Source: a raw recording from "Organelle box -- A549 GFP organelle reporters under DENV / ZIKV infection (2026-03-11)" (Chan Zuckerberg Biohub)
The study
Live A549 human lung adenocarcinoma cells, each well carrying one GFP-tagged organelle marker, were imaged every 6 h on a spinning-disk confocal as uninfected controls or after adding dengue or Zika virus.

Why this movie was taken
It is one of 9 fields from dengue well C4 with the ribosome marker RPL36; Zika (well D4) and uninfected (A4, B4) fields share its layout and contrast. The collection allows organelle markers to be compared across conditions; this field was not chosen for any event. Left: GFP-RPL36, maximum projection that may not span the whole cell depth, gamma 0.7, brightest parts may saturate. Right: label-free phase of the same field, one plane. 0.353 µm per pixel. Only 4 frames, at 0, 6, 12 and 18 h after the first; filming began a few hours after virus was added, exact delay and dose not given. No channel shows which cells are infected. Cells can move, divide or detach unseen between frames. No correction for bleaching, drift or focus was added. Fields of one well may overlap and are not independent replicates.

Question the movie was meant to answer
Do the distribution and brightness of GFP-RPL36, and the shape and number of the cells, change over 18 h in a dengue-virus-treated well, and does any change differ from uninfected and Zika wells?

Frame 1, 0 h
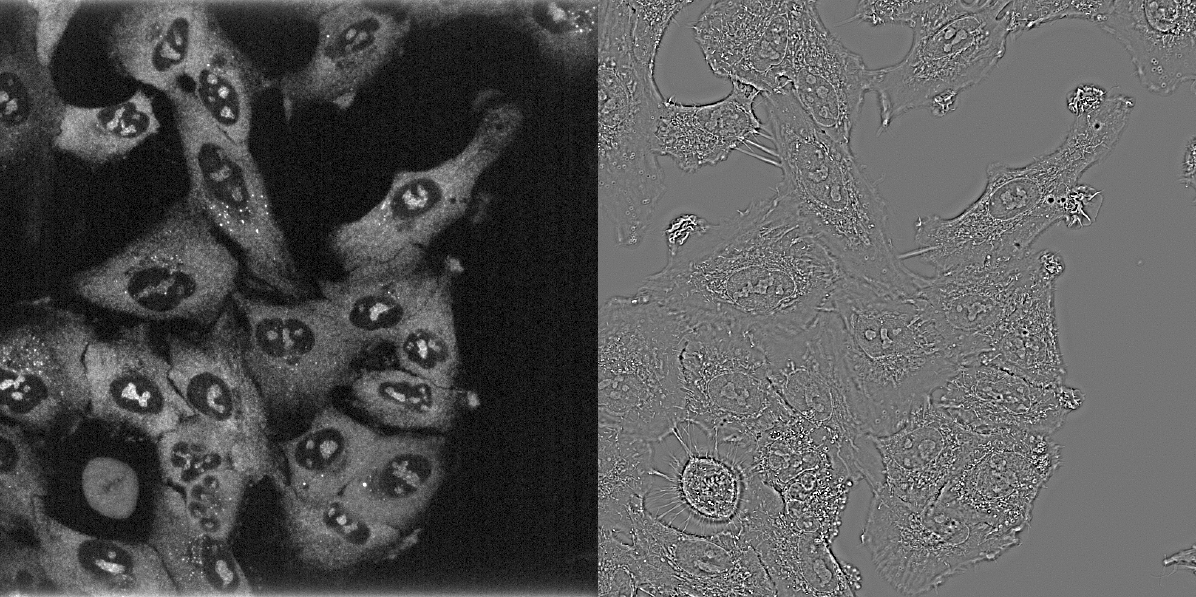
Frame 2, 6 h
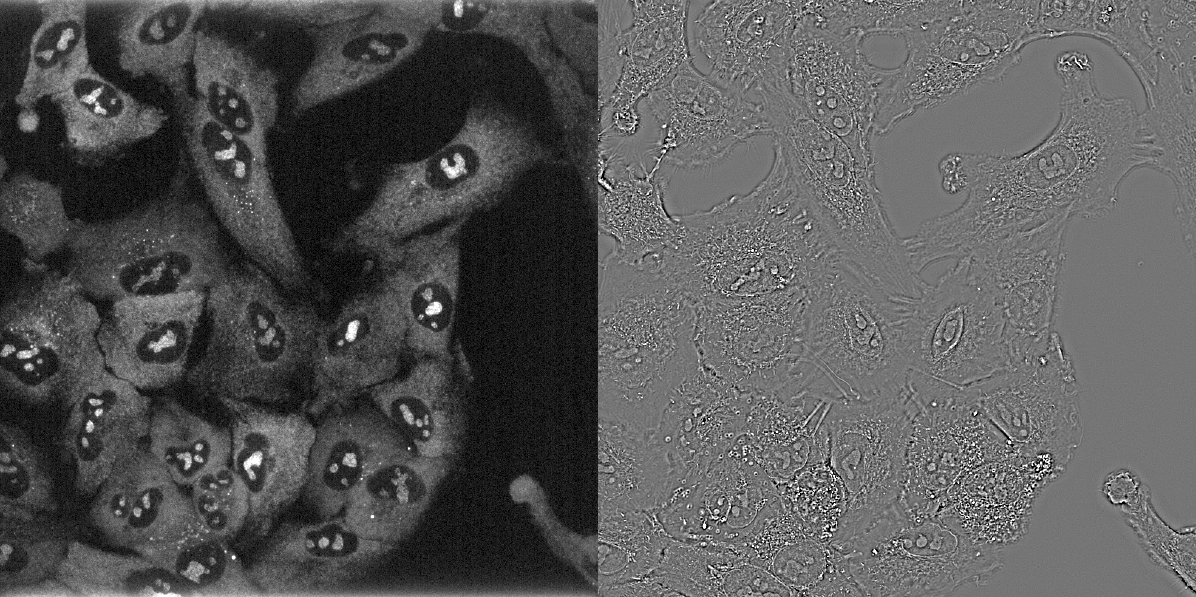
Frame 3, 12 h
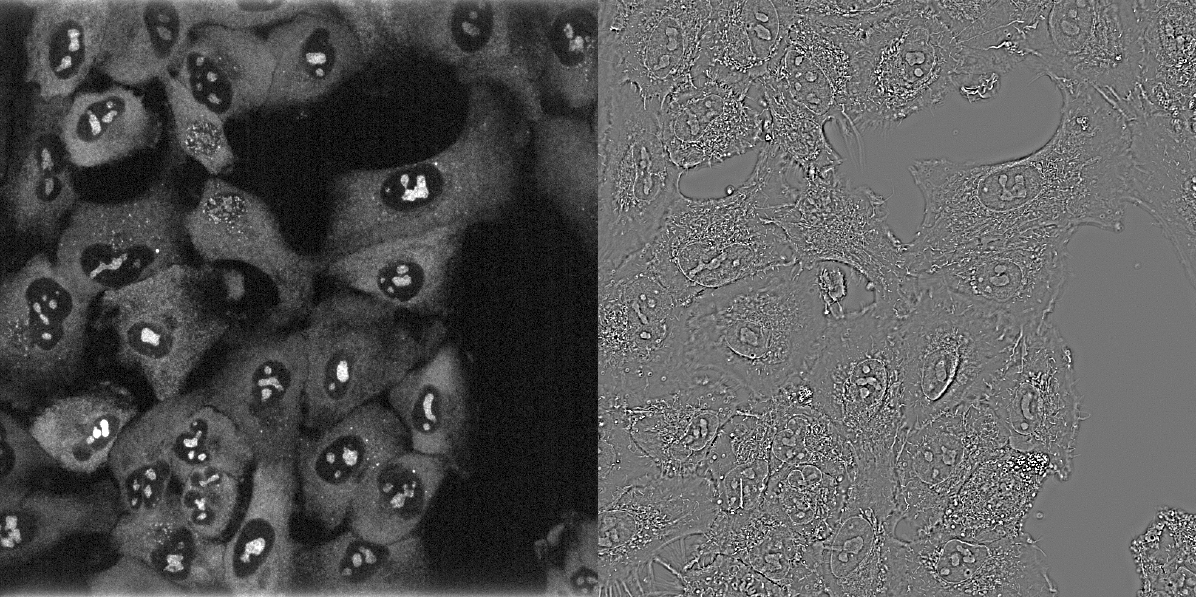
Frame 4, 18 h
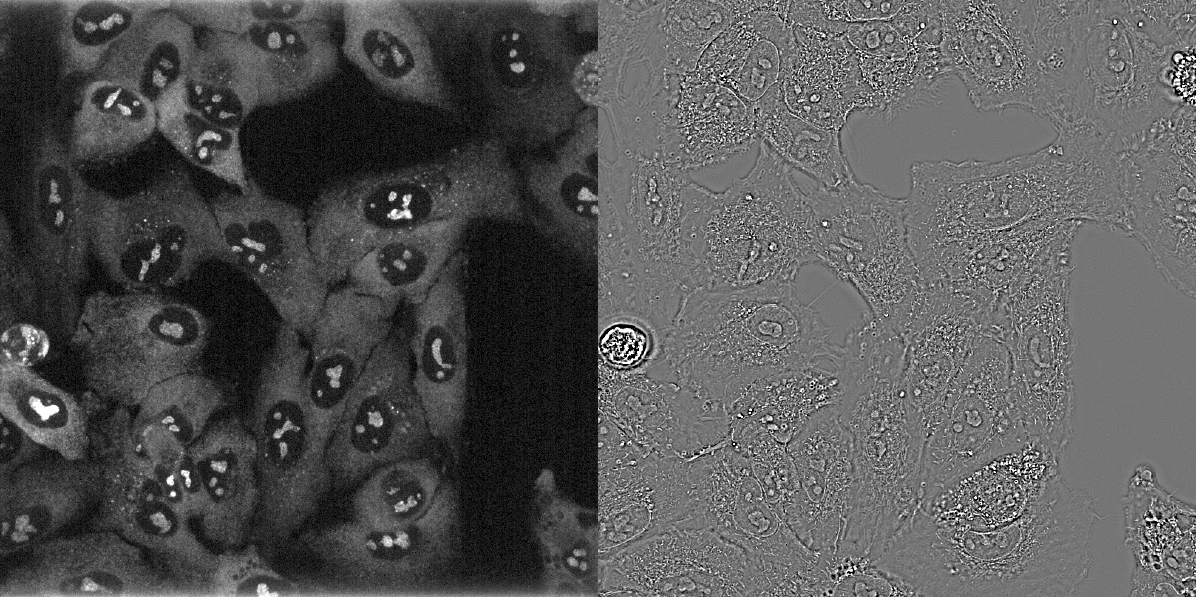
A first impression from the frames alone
Border cells acquire clustered RPL36-free spaces while keeping nucleoli. At 18 h two border cells hold clusters of round spaces about 2 µm across that exclude GFP-RPL36, with coarse phase texture, yet their nucleoli remain. Larger vacuole networks occur in another dengue field and a Zika field but not in three uninfected fields. Zika elsewhere swells the ER into vacuoles before paraptosis-like death (PMC6971992), so virus-driven ER swelling is a plausible guess. Lipid droplets, macropinosomes, swollen endosomes or edge stress could also exclude ribosomes, and infection is unmarked.

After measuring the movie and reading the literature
Small watery bubbles in dengue-well lung cells
After 18 hours, 2 cells in one dengue-treated field hold small clusters of ribosome-free bubbles about 2 µm wide; this field is no richer in such spots than an uninfected one, although one other dengue field and one Zika field hold far larger bubble networks that three uninfected fields lack.

No channel marks infection or any vacuole membrane, so cause cannot be tested here; and the one count that could have supported virus enrichment in this field did not.

A ribosome marker fills the cytoplasm, so a ribosome-free compartment appears as a hole. At 18 h, 2 cells show clusters of them. One, cut by the bottom border, has five holes 1.4-1.8 µm wide, each losing 37-54% of surrounding GFP; another, at the right border, has about nine, beside a nucleus with bright nucleoli. In both, holes sit on dark phase spots, so they are real structures. A maximum projection would tend to fill such holes, not make them. Dense nucleoli are bright in the same phase image, so dark holes suggest watery contents and argue against lipid; phase is a single reconstructed plane, and ringing weakens this inference.

The granular cell followed at the patch edge remains at 18 h without comparable holes; the vacuolated cells are others. I saw no clusters at 6 or 12 h, but both cells lie across the border, so acquisition by the same cells is inferred.

The striking cases lie elsewhere. At 18 h another field of the same well has at least 3 cells with vacuoles, from 2-3 µm holes to polygonal spaces with thin walls; a Zika field has at least 2 cells with irregular large spaces. I saw no such networks in 3 uninfected fields, scored by eye and not blind. Counts of GFP holes with dark phase rose from 4.1 to 7.4 per 1000 µm² in DENV_3 and 3.8 to 6.7 in ZIKV_7, ending at 1.8-3.4 in uninfected fields. Crowding rose similarly in one uninfected field. The field under test stayed flat, 3.4 to 3.6, level with one control; its largest automated cluster (6) is matched in uninfected1_4 (8 and 6), and an earlier detector showed it falling. An uninfected cell has a similar small cluster. So these 2 cells cannot be assigned to virus. The large networks are suggestive, from one well per virus.

The nearest opened work is PMC6971992, reviewing ER-derived vacuoles and paraptosis-like death in Zika infection; PMC7508361 shows vacuolated Zika-infected myoblasts. The primary Zika paper could not be opened, and no paper accompanies the data. Left as new, if shown, is dengue in A549. The deciding step is blind scoring of all 35 fields, then the archive's LAMP1 and PNPLA2 lines, then ER-lumen marking with NS3 or double-stranded RNA staining.

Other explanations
Swollen endosomes, lysosomes or macropinosomes, about 40%: same look; small clusters and the uninfected near match favour it; untested without a dextran or LAMP1 channel.
Lipid droplets, about 12%: also exclude ribosomes, but should be bright in phase and these are mostly dark. Not conclusive: one filtered, reconstructed plane.
Ordinary background vacuoles of A549 cells, unrelated to virus, about 45% as the cause of these two cells: supported by equal density in uninfected1_8 and clusters as large in uninfected1_4. It explains the large networks less well.
Crowding: does not explain the networks, since cell-covered area counted rose about as much in uninfected1_4 (11,565 to 24,834 µm²) as in DENV_3 (12,597 to 27,589 µm²), without networks in the former.
Imaging artefact, under 5% for the GFP holes: a maximum projection tends to fill holes rather than create them, so it may hide vacuoles. It can show gaps, folds or thin regions as dark; the round holes lie inside cytoplasm. Phase reconstruction can ring beside bright granules, so phase darkness alone is weak; the agreement of two channels is the evidence. Depths assume the stated gamma and are approximate.

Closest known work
Nearest opened: PMC6971992 (keyword passages), a review: Zika infection forms extensive ER-derived vacuoles ending in paraptosis-like death, citing Monel 2017. Same: large cytoplasmic vacuoles in virus-treated cells. Differs: Zika, infection and ER origin established; here no marker.
PMC7508361 (opened, keyword passages): Zika-infected human myoblasts, strong vacuolization by electron microscopy at 48 h. Differs in cell type, virus and time.
PMC5470047 (Monel 2017): tried, not in the open collection; known only through the two above, so whether it tested dengue or A549 is unknown to me.
PMC8121593 (not opened, abstract): dengue exposure vacuolates monocytic phagocytes through TNF-alpha.
PMC9555206 (not opened, abstract): Zika-induced vacuoles in neural progenitors.
Left as possibly new: only such vacuoles in a dengue-treated A549 well, with cause unproven.

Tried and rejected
A GFP-only spot detector did not separate main from controls: strong spots at 18 h were 24 in main against 29, 19 and 18 in uninfected fields. A multiscale joint detector missed the bottom cell as a cluster and gave main no excess. A check returned no output and was rerun in lighter form, with thresholds chosen after the images had been seen. The deepest minima listed for the granular cell and the 12 h boxes were gaps, nuclei or borders, so that list is not a test of absence. Rejected: that a vacuolated cell is the tracked granular edge cell.

